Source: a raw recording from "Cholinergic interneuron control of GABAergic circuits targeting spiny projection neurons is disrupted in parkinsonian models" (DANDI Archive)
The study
Striatal cholinergic interneurons release acetylcholine, which acts on GABAergic interneurons that regulate spiny projection neurons. The authors compare this circuit in healthy mice and mouse models of Parkinson's disease.

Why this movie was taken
It is one of many trials imaging electrically evoked acetylcholine release in 280 µm sagittal brain slices from control and model mice; it was not chosen for what it shows. This is a control mouse (C57BL/6 male; mouse 1, slice 1, field 1, trial 1). Two-photon imaging (920 nm) of GRAB-ACh3.0, a membrane sensor that brightens when it binds extracellular acetylcholine. Left: fluorescence, fixed contrast. Right: dF/F against the 3 s before the pulse, black -20% to white +150%, more heavily smoothed, dim pixels damped. One electrical pulse is logged at 4.95 s, from a bipolar electrode outside the field. The clip runs 0 to 11.2 s, 219 frames, about 0.05 s apart. The field is a disc 50 µm across (0.13 µm per displayed pixel); black corners and central dot are unscanned. Fine flicker is photon noise. Smoothing over 3 frames slightly blurs timing; motion and bleaching are uncorrected. No structures are labelled.

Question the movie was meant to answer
Does sensor fluorescence in this field change around the pulse, and if so when, where and for how long?

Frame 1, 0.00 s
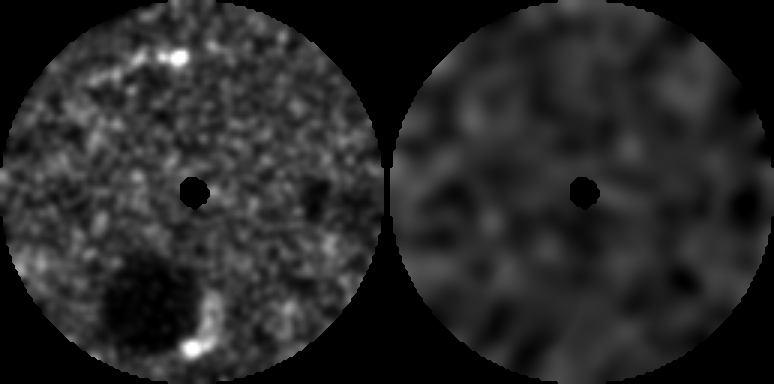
This slice of striatum is in its pre-stimulus state, with no organised acetylcholine release visible. The neuropil starts about 7% brighter than its later baseline, evenly from centre to rim. That evenness fits the sensor's first exposure to the laser better than release from local axons, and the faint patches on top of it are no more than photon noise would give. None of this means acetylcholine is absent: in other slice work cholinergic interneurons fire spontaneously, and any steady tone would be absorbed into the baseline.

The sensor sits in the plasma membrane, so the grainy fluorescence filling the field is probably neuropil, a tight weave of sensor-bearing dendrites, axons and other fine processes. The round dark body, about 12–13 µm across, excludes the sensor and fits a neuronal soma, perhaps a spiny projection neuron, though a cross-cut vessel is possible. The bright crescent beside it and the thin beaded strand on the opposite side of the field may be sensor-rich membrane or autofluorescent material.

Cholinergic interneurons are few, but their axons branch densely through this neuropil. Known work shows that acetylcholine excites GABAergic interneurons through nicotinic receptors [PMC9142149], and that acetylcholinesterase clears it quickly. The pulse at 4.95 s should depolarise local axons, cholinergic ones included. The test is whether enough transmitter reaches these membranes to brighten the sensor, how uniformly, and how fast the signal decays as acetylcholine is cleared and unbinds.

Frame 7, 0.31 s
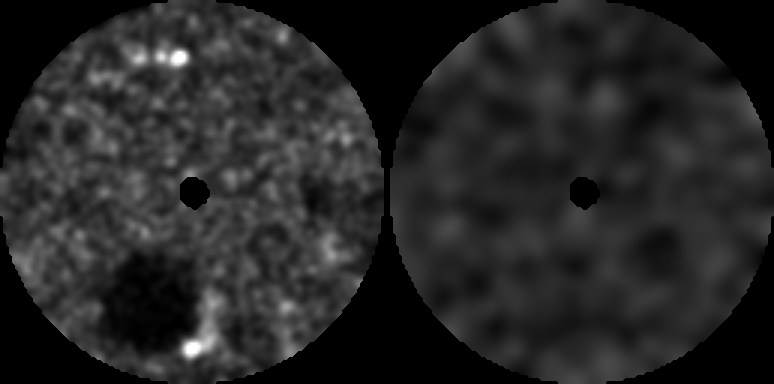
The striatal tissue stays at rest over this third of a second, with no acetylcholine release that the sensor can resolve. Faint patches in the dF/F map appear in one place and fade or reform elsewhere within a few frames. They do not grow, spread or hold to any dendrite-like or axon-like shape, so they are best read as photon noise rather than local release.

The soma-like dark body, the crescent against it and the beaded strand all keep their positions, so the tissue is not visibly drifting and a later brightening would be hard to blame on movement.

Any cholinergic interneuron axons here may still release transmitter spontaneously. Single small release events, quickly hydrolysed by acetylcholinesterase, could be lost in this noise, whereas a synchronised volley across many axons should not be. The quiet field therefore rules out a large, field-wide transient in this interval, but not low-level tone.

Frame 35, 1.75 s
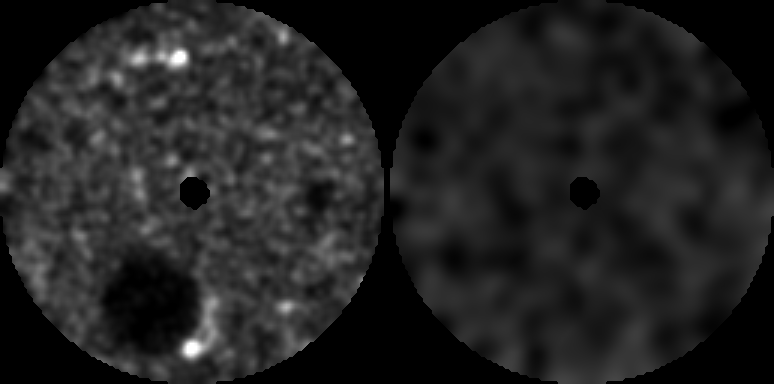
The striatal tissue stays at rest, and the sensor resolves no acetylcholine transient over these 1.4 s. Faint dF/F patches come and go at different sites from frame to frame, and none persists along a process or spreads through the neuropil. What does change is the whole field, which dims smoothly from about 6% above its reference level to about the reference level itself. A fall in acetylcholine could do this, but other slices in this study, from a second control mouse and a model mouse, also dim by several percent in their first two seconds. Early bleaching or another effect of starting the laser is therefore the likelier cause.

In other slice work, cholinergic interneurons fire spontaneously, so axons crossing this field have probably fired during the interval. If they fire out of step, each release would be small and quickly hydrolysed, giving weak tone rather than a visible wave. The soma-like dark body, crescent and beaded strand hold still. This stretch precedes the 3 s reference period, and its slow slope means that changes of a few percent later on should not be read as changes in acetylcholine tone.

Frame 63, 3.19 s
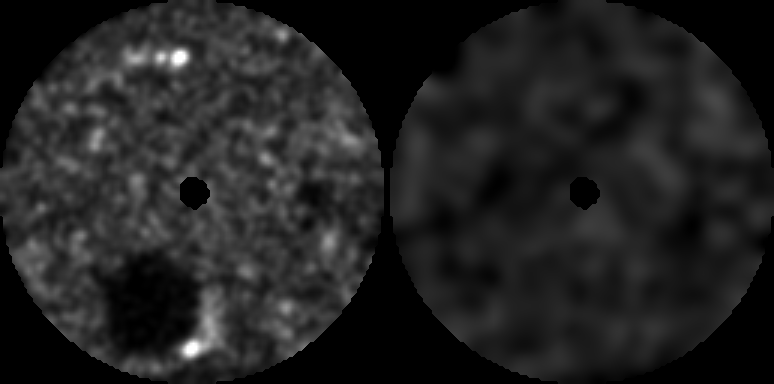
The striatal tissue remains at rest, and no acetylcholine release stands out from noise. Each faint dF/F patch is gone or elsewhere about a quarter of a second later, including those in the neuropil opposite the soma-like dark body, and none follows a process or spreads. From about 1.95 s the recording is inside its own reference period, so an average near zero is partly built in. What the record adds is that no brief, synchronous release interrupts the baseline. Steady tone from unsynchronised cholinergic interneurons remains possible.

The early decline continues but slows: the field average slips by only another 2–3 percentage points, to slightly below the reference level by the end. That flattening course fits bleaching that is fastest when scanning begins. The beaded strand and the crescent stay bright and in place, which shows stable material but not its identity. The pulse may help: responsive sensor-bearing membrane should brighten with acetylcholine, whereas autofluorescent material should not.

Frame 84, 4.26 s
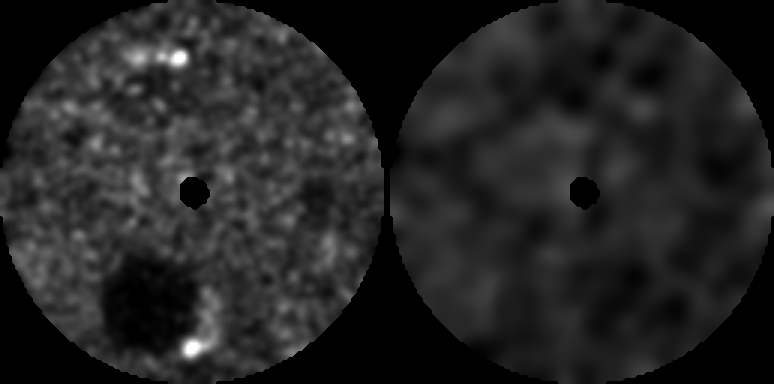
A small, unevoked acetylcholine release may be passing through part of this tissue about 0.9 s before the pulse. Between about 3.94 and 4.05 s the sensor steps up by roughly 8–9 percentage points, to about 6% above baseline, in the neuropil of one half of the field, the half holding most of the soma-like body and the strand. It stays there until 4.26 s, while the other half hardly moves. The rise is broad and diffuse, seen at 4.11 s and again at 4.26 s with a changing outline, and it is less than a tenth of what a strong evoked response could give this sensor.

An average over half the field should suppress photon noise, and no other step in this baseline is as large. A few cholinergic axons firing nearly together could cause it. It is still one weak event at the limit of detection, and the fine mottling within it is noise, so release is probable rather than shown. A smooth decay from the same region would strengthen the case.

Besides the soma-like body, a smaller sensor-poor spot, roughly 4–5 µm across, recurs at one place in the neuropil on the far side of the centre. Its persistence suggests real structure, perhaps a thick process or small capillary in cross-section. The landmarks hold still, so tissue movement does not explain the step.

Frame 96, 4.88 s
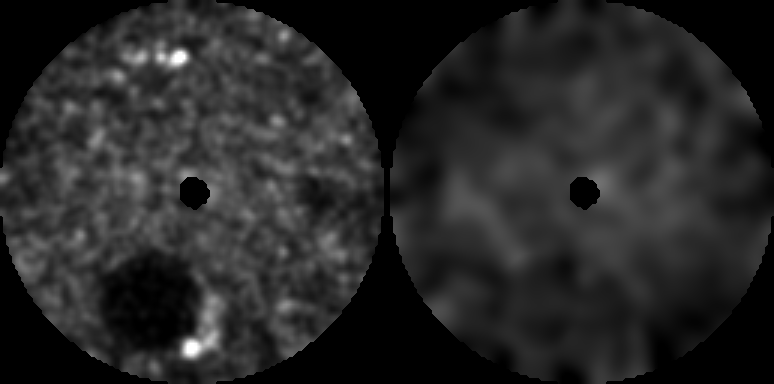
The striatal tissue stays at rest until about 4.8 s, then the acetylcholine sensor shows a faint, broad rise at 4.88 s. The rise averages about 9% across the neuropil, reaching around 20% near the field centre and almost nothing at the rim. Unlike the earlier scattered patches, it lifts much of the field together, so it is more than flicker.

It appears about 0.07 s before the logged pulse, so it cannot simply be called evoked release. The three-frame smoothing could carry the start of a response backward into this frame, and other slices in this study show the same faint, centre-first frame just before the pulse, so smoothing is the best explanation. A coincidental spontaneous release is much less likely. If the pulse has recruited cholinergic axons, the rise should grow steeply and across the field in the next frames.

The weak rise in one half of the field at 4.05–4.26 s falls to about half within 0.1 s, and that half stays only about 3% above baseline afterward. This is compatible with a small release being cleared, but too noisy to prove it. The soma-like body, crescent and strand hold still, so movement does not explain the new rise.

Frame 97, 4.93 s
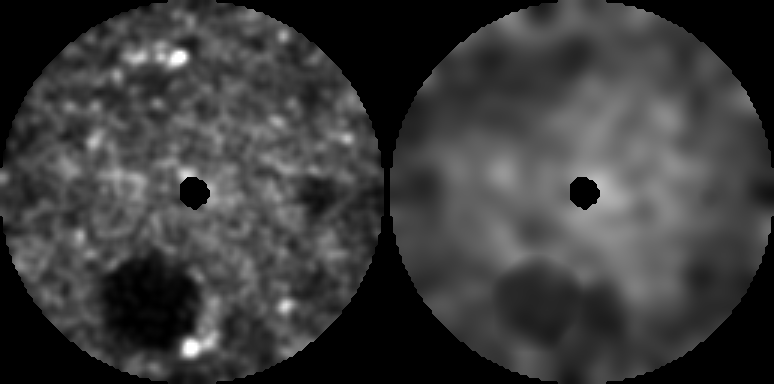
Acetylcholine is now reaching sensor-bearing membranes through most of the neuropil, probably because the pulse has made many cholinergic axons release together. The sensor climbs from about +9% to about +38% on average in one frame, too broad and steep for the earlier flicker. This supports reading the 4.88 s rise as the smoothed leading edge: this frame draws on the next one, and the logged pulse falls within that window, so onset cannot be timed more finely.

The rise is strongest around the field centre, near +60%, and weakest toward the rim, near +20%. Slices from other mice in this study show the same centre-first order, although their axons and electrode positions must differ. A scan that samples centre and rim at different times explains this better than a central hotspot of release.

The soma-like body stays dark, as expected for a sensor-free interior. The crescent beside it and the brightest bead of the strand lag behind nearby neuropil, favouring autofluorescent or poorly responsive material. The dimmer beads of the strand have begun to brighten about as much as the rim around them, so they are probably ordinary sensor-bearing membrane.

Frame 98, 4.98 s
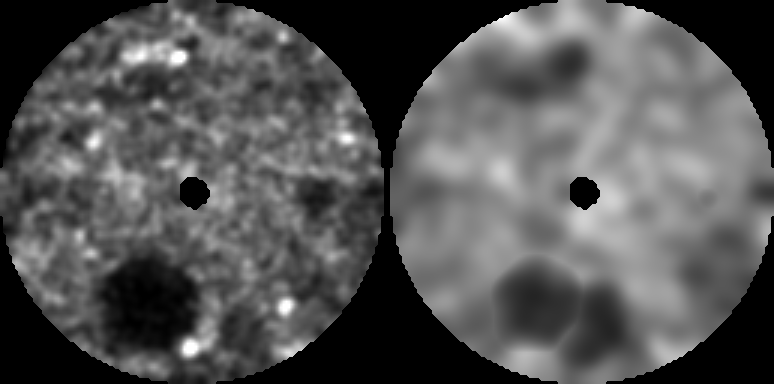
Acetylcholine now reaches sensor-bearing membrane across nearly the whole neuropil, as expected if the pulse recruits many overlapping cholinergic axons at once. The sensor climbs from about +40% to about +70% on average in one frame, with patches above +100%, so release and sensor binding still outpace clearance. The previously weak rim has largely caught up, favouring scan timing and smoothing over a central hotspot or a spreading wave.

The response is not perfectly even. One small patch of neuropil, about midway between the centre and the rim, stays brighter than its neighbours in both frames. It could mark denser release sites or better sensor expression, but two overlapping smoothed frames cannot decide. Several bright puncta also stand out in the fluorescence, one of them between the crescent and the rim. They gain about 80%, like the neuropil, so they are probably sensor-rich membrane rather than special release sites.

The soma-like body remains dark with a sharper outline, consistent with a sensor-free interior. The crescent and the brightest bead of the strand gain less than about 20%. High resting brightness alone does not explain this for the crescent: the punctum and the dimmer strand beads are about as bright at rest as its dimmer arm, yet they respond strongly. The crescent is therefore probably autofluorescent or poorly responsive material.

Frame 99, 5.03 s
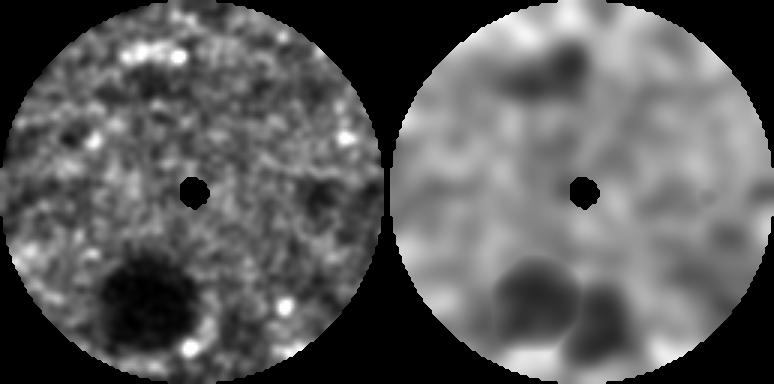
The acetylcholine response is levelling off: the sensor now holds at roughly +70–90% across most of the neuropil, averaging close to +80%, after two frames of steep gains. At this plateau, new binding is probably about balanced by clearance and unbinding. Transmitter itself may already be falling. In other striatal slices, inhibiting acetylcholinesterase lengthened this sensor's single-pulse signal without significantly raising its peak [PMC13449880], so hydrolysis there shaped the decay more than the height.

The remaining gains are mostly toward the rim, including beyond the beaded strand, while neuropil beside the field centre eases from about +82% to +73%. This continues to fit scan timing and smoothing better than a spreading wave. The patch that stood out midway to the rim is fainter and now resembles its neighbours, so much of its prominence was probably noise rather than a lasting release site.

The soma-like body, crescent and brightest bead still barely respond. A weakly responding band also lies beside the strand, where resting fluorescence is low. It may be a sensor-poor structure, although damping of dim pixels would also suppress its dF/F.

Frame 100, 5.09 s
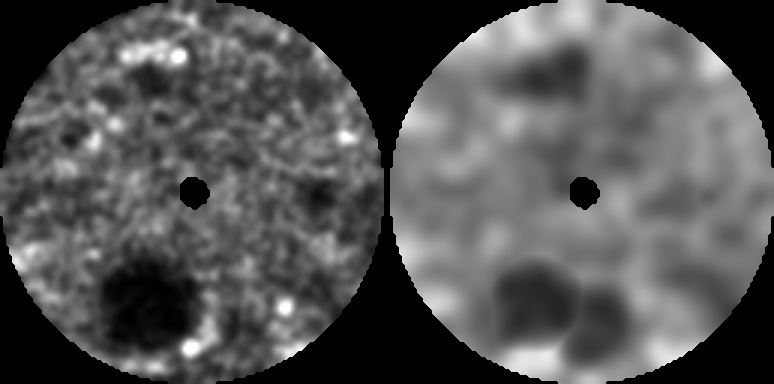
The acetylcholine response has passed its peak, and clearance and unbinding from the sensor now outpace new binding. Across most of the neuropil the signal slips from an average near +80% to about +67%, ending a plateau that lasted only about one or two frames. Because the fall is shared by tissue far apart, it probably reflects a brief, synchronous release ending, with acetylcholinesterase hydrolysing the transmitter. Free acetylcholine has probably fallen further than the sensor shows, since the signal also waits for unbinding.

The neuropil around the field centre falls first and furthest, while parts of the rim stay brighter. The centre led the rise too, so the same scan-timing explanation fits, although slower clearance at the rim is not excluded.

The weak band beside the strand persists and overlaps both the brightest bead and an adjacent dark spot in the resting tissue. It therefore probably combines a poorly responsive bead with a sensor-poor structure, not one process.

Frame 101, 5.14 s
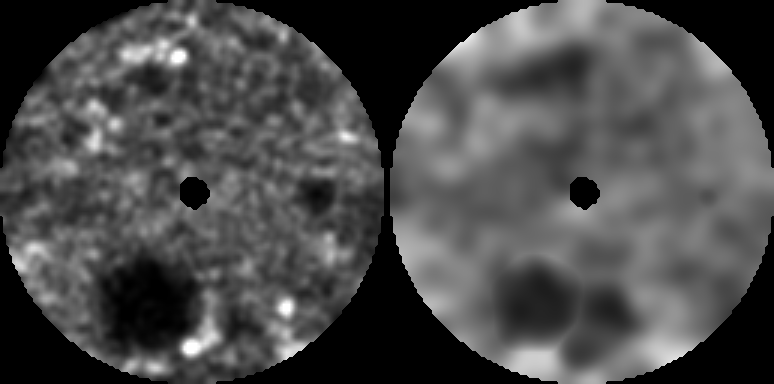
Acetylcholine continues to leave the sensor without visible replenishment: in most of the neuropil the signal drops again, from an average near +67% to about +55%. About 0.1 s after the plateau, the tissue has therefore lost nearly a third of its peak response. Such a steady fall fits one brief release cleared by acetylcholinesterase, and the sensor shows no second rise that would suggest renewed cholinergic firing. Since unbinding adds its own delay, this still sets only an upper limit on how long free acetylcholine lasts.

Parts of the rim, especially beside the soma-like body and beyond the strand, stay well above the centre, but other rim neuropil has fallen close to it. Scan timing alone should delay the rim evenly, so local differences in release, clearance or sensor expression, or noise, may contribute. The bright punctum between the crescent and the rim also lags, still near +75%, and may lie where acetylcholine lasts longer.

The small sensor-poor spot far from the soma responds nearly as much as its surroundings in dF/F, probably because neighbouring membrane contributes through blur and smoothing.

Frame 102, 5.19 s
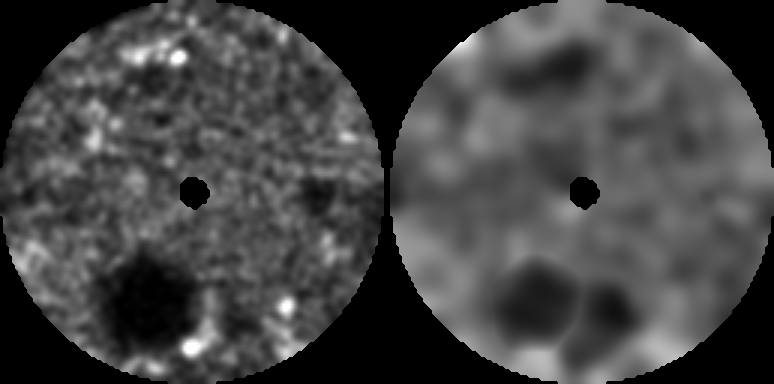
Acetylcholine is still leaving the sensor, but more slowly: most of the neuropil slips from about +55% to about +46% on average, a smaller step than the two before. The tissue has now lost a little over two-fifths of its peak signal within about 0.15 s of the plateau. A shrinking step is what a decaying pool of bound sensor would give after one brief release, with acetylcholinesterase probably having already removed much of the free transmitter. Unbinding here must be at least as fast as this fall, apart from the smoothing. No field-wide rebound appears, so the sensor gives no sign of a second synchronous release.

The rim beyond the strand has also dimmed, though neuropil around the soma-like body, near the rim, remains relatively high. The punctum between the crescent and the rim still holds near +67%, so its slower fall persists. A small patch beside the small sensor-poor spot brightens against the general decline, but it is isolated and no larger than the surrounding mottling, so noise is likelier than renewed local release.

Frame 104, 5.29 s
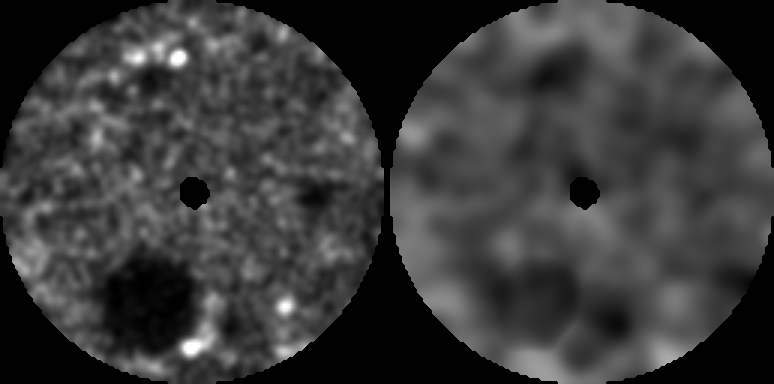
Acetylcholine keeps leaving the sensor over this 0.1 s, and most of the neuropil falls from about +46% to about +32% on average. About three-fifths of the peak response is gone some 0.25 s after the plateau, while the tissue is still above baseline. The loss per frame is smaller than just after the peak, which still fits one brief release. Free transmitter has probably been mostly hydrolysed already, leaving sensor unbinding to set much of this tail.

The patch beside the small sensor-poor spot has faded, supporting noise. Another small patch, in the neuropil between the soma-like body and the field centre, outlasts its neighbours, but smoothing makes these frames share data, so lasting release is not shown. The punctum between the crescent and the rim is still near +60%, almost twice the field average, after about five frames of lagging. Longer-lasting transmitter at that site is possible, though a slight focus shift could contribute.

Rim neuropil on the soma side stays relatively high while part of the opposite rim has sunk low. This one-sidedness argues against scan timing alone. The soma-like body stands out less mainly because the surrounding response is shrinking.

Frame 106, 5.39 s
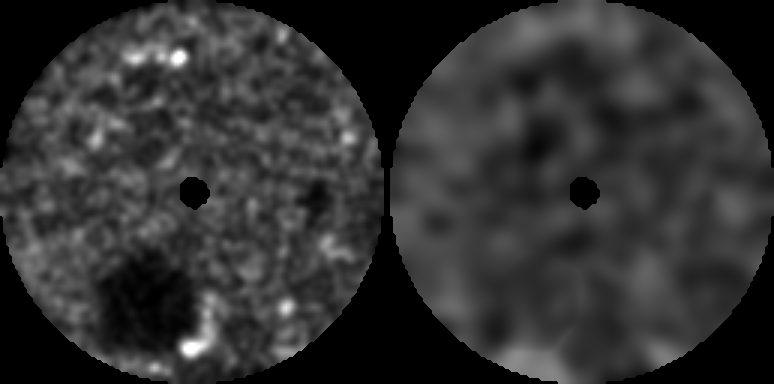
Acetylcholine continues to come off the sensor, and most of the neuropil slips from about +32% to about +21% on average over 0.1 s. Some 0.35 s after the plateau, about three-quarters of the peak response is gone, but the tissue is still above baseline. Each step down is smaller than the early ones, as expected for one brief release. The free transmitter has probably been mostly hydrolysed, so this tail may largely reflect sensor unbinding.

The patch between the soma-like body and the field centre fades with the rest, so it gives no sign of continuing release. The slow punctum between the crescent and the rim has now dropped to near +25%, so any longer-lasting transmitter there is also ending. A small area between the centre and the beaded strand falls to about baseline, but at this signal level noise could do that.

Neuropil at the extreme rim beyond the soma-like body remains clearest above baseline, averaging nearly +40%. Slower clearance there is possible, though edge smoothing or a small tissue shift could contribute. The soma-like body now nearly merges with its surroundings, because little response remains to contrast with it.

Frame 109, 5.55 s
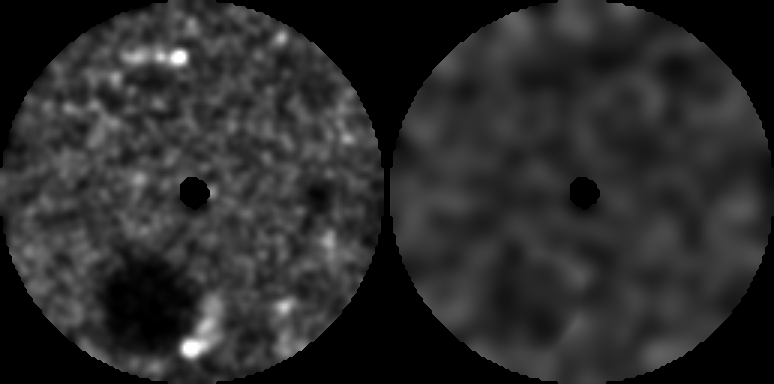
Little acetylcholine is left on the sensor. Most of the neuropil slips from about +21% to about +13% on average over 0.16 s, with little clear change in the last frame or two. About half a second after the plateau, more than four-fifths of the evoked response is gone, and the tissue shows no second synchronous release. The flattening fits the end of a decay, probably sensor unbinding with a little residual transmitter, although slow drift could also leave a small offset.

The extreme rim beyond the soma-like body falls from nearly +40% to about +20% by 5.50 s, only slightly above its neighbours. It had stayed above them throughout the decay, so noise alone is unlikely. A stronger or slower local response and an edge effect both remain possible. The soma-like body is faintly darker than its surroundings again, which supports a small remaining neuropil signal. Arc-like patches between the centre and the rim change shape between frames, so they are not traceable processes. The crescent and beaded strand stay put.

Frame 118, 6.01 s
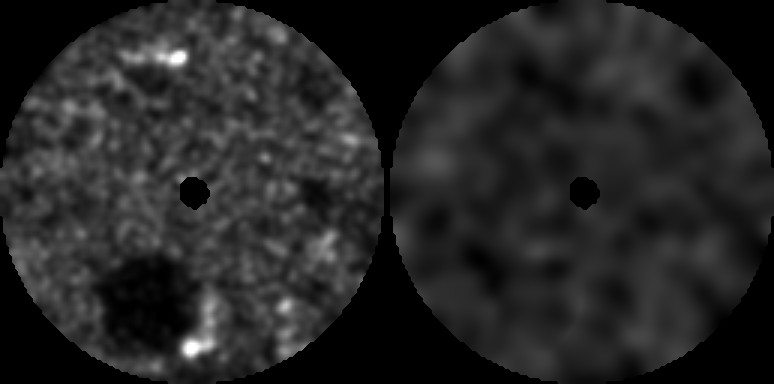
The evoked acetylcholine signal is down to a small tail: most of the neuropil eases from about +13% to about +6%. Nearly all of that loss comes by about 5.7 s, and from there the field average holds almost level. By about 0.8 s after the pulse nine-tenths of the peak is gone, but the response is not quite over, because the average still sits a few percent above its pre-pulse level at 6.01 s. The overall fall is close to a single exponential with a time constant near 0.28 s, with this tail slightly slower. It could be the last bound sensor, a little late transmitter, or drift. No second synchronous release appears.

In other work, cholinergic interneurons fire a burst and then pause after strong thalamic input [PMC12187130]. A pause that removed appreciable tone could pull the sensor below its resting level, but no field-wide undershoot appears here. Weak tone, or a dip smaller than the tail, would also look like this.

A small patch of neuropil beside the field centre brightens at 5.65–5.75 s and is gone by 5.86 s. It is no stronger than the surrounding mottling, so noise is likelier than local release. The soma-like body no longer stands out in dF/F by about 5.96 s, as expected once its surroundings almost stop responding.

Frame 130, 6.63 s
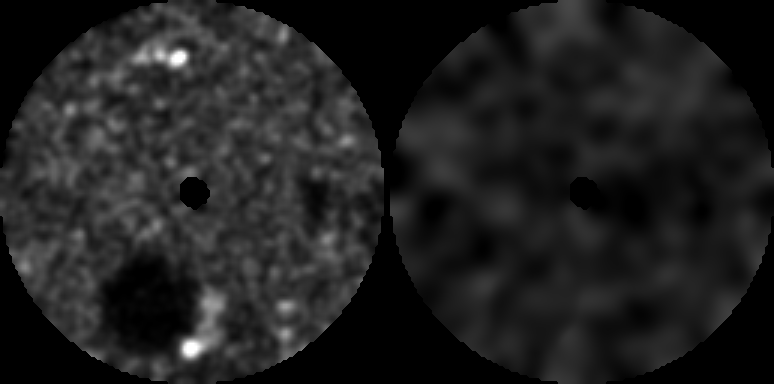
The striatal tissue completes its return to rest, and the sensor shows no second synchronous acetylcholine release over these 0.6 s. The neuropil's average falls from about +6% to baseline by roughly 6.5 s, so the faint tail of the response lasted about 1.5 s after the pulse, and it lies perhaps a percent below baseline at 6.63 s. That last step is no larger than the flicker between frames. A cholinergic pause that lowered resting tone could produce such a dip, but slow bleaching or noise would do the same. A real pause should hold the whole field low and then let it recover.

A small patch of neuropil opposite the soma-like body brightens at 6.11 s and is gone by 6.22 s, too brief and isolated to call local release. The return to baseline suggests that the small offset left at 5.55 s was mostly the end of the decay rather than drift. The soma-like body, crescent and strand stay put, so the tissue shows no lasting displacement after the pulse.

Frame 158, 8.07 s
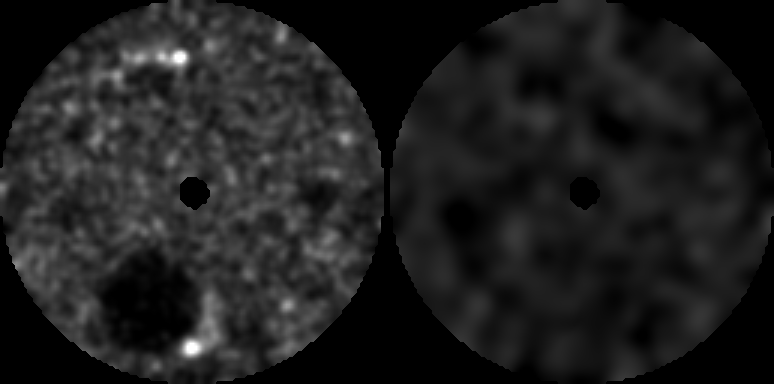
The striatal tissue has settled back to rest, and the sensor reports no further synchronous acetylcholine release up to about 3.1 s after the pulse. The neuropil stays at about baseline, perhaps a few percent below, and its faint bright and dark patches change place between the moments sampled.

The possible dip at 6.63 s does not develop into a clear field-wide drop followed by recovery, so these frames give no support for a pause in cholinergic firing. A pause would still be invisible if resting tone were too low for the sensor to register its loss. If the average really is slightly low, its lack of recovery fits slow bleaching better.

Single axons may be firing again out of step, as in other slice work, but their release would be lost in this noise. The soma-like body, crescent, strand and the sensor-poor spots beside the strand and across the field keep their positions, so the evoked response leaves no visible lasting change in the tissue.

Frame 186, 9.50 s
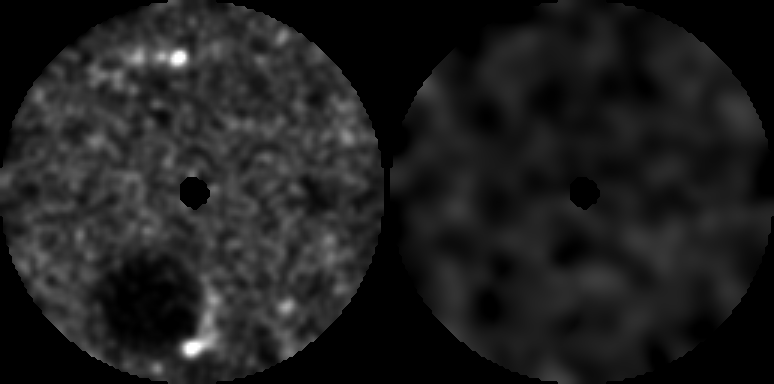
The striatal tissue stays at rest, and the sensor reports no synchronous acetylcholine release up to about 4.5 s after the pulse. The neuropil remains at about baseline, perhaps a few percent below, with no steady trend. If slow bleaching causes that offset, it adds too little over these 1.4 s to see.

One site in the neuropil beside the field centre, on the side toward the soma-like body, is faintly raised at 8.53 s and again at 9.04 s, but not clearly at 9.25 s. Repeated release from a local cholinergic axon could do this, but the patch changes shape and is no stronger than other mottling. At 9.04 s it curves around the centre, which would fit noise along a spiral scan path better than an axon.

The lasting quiet supports one brief, self-limited release. It says little about unsynchronised firing, which could continue unseen. The soma-like body, crescent and strand hold their places.

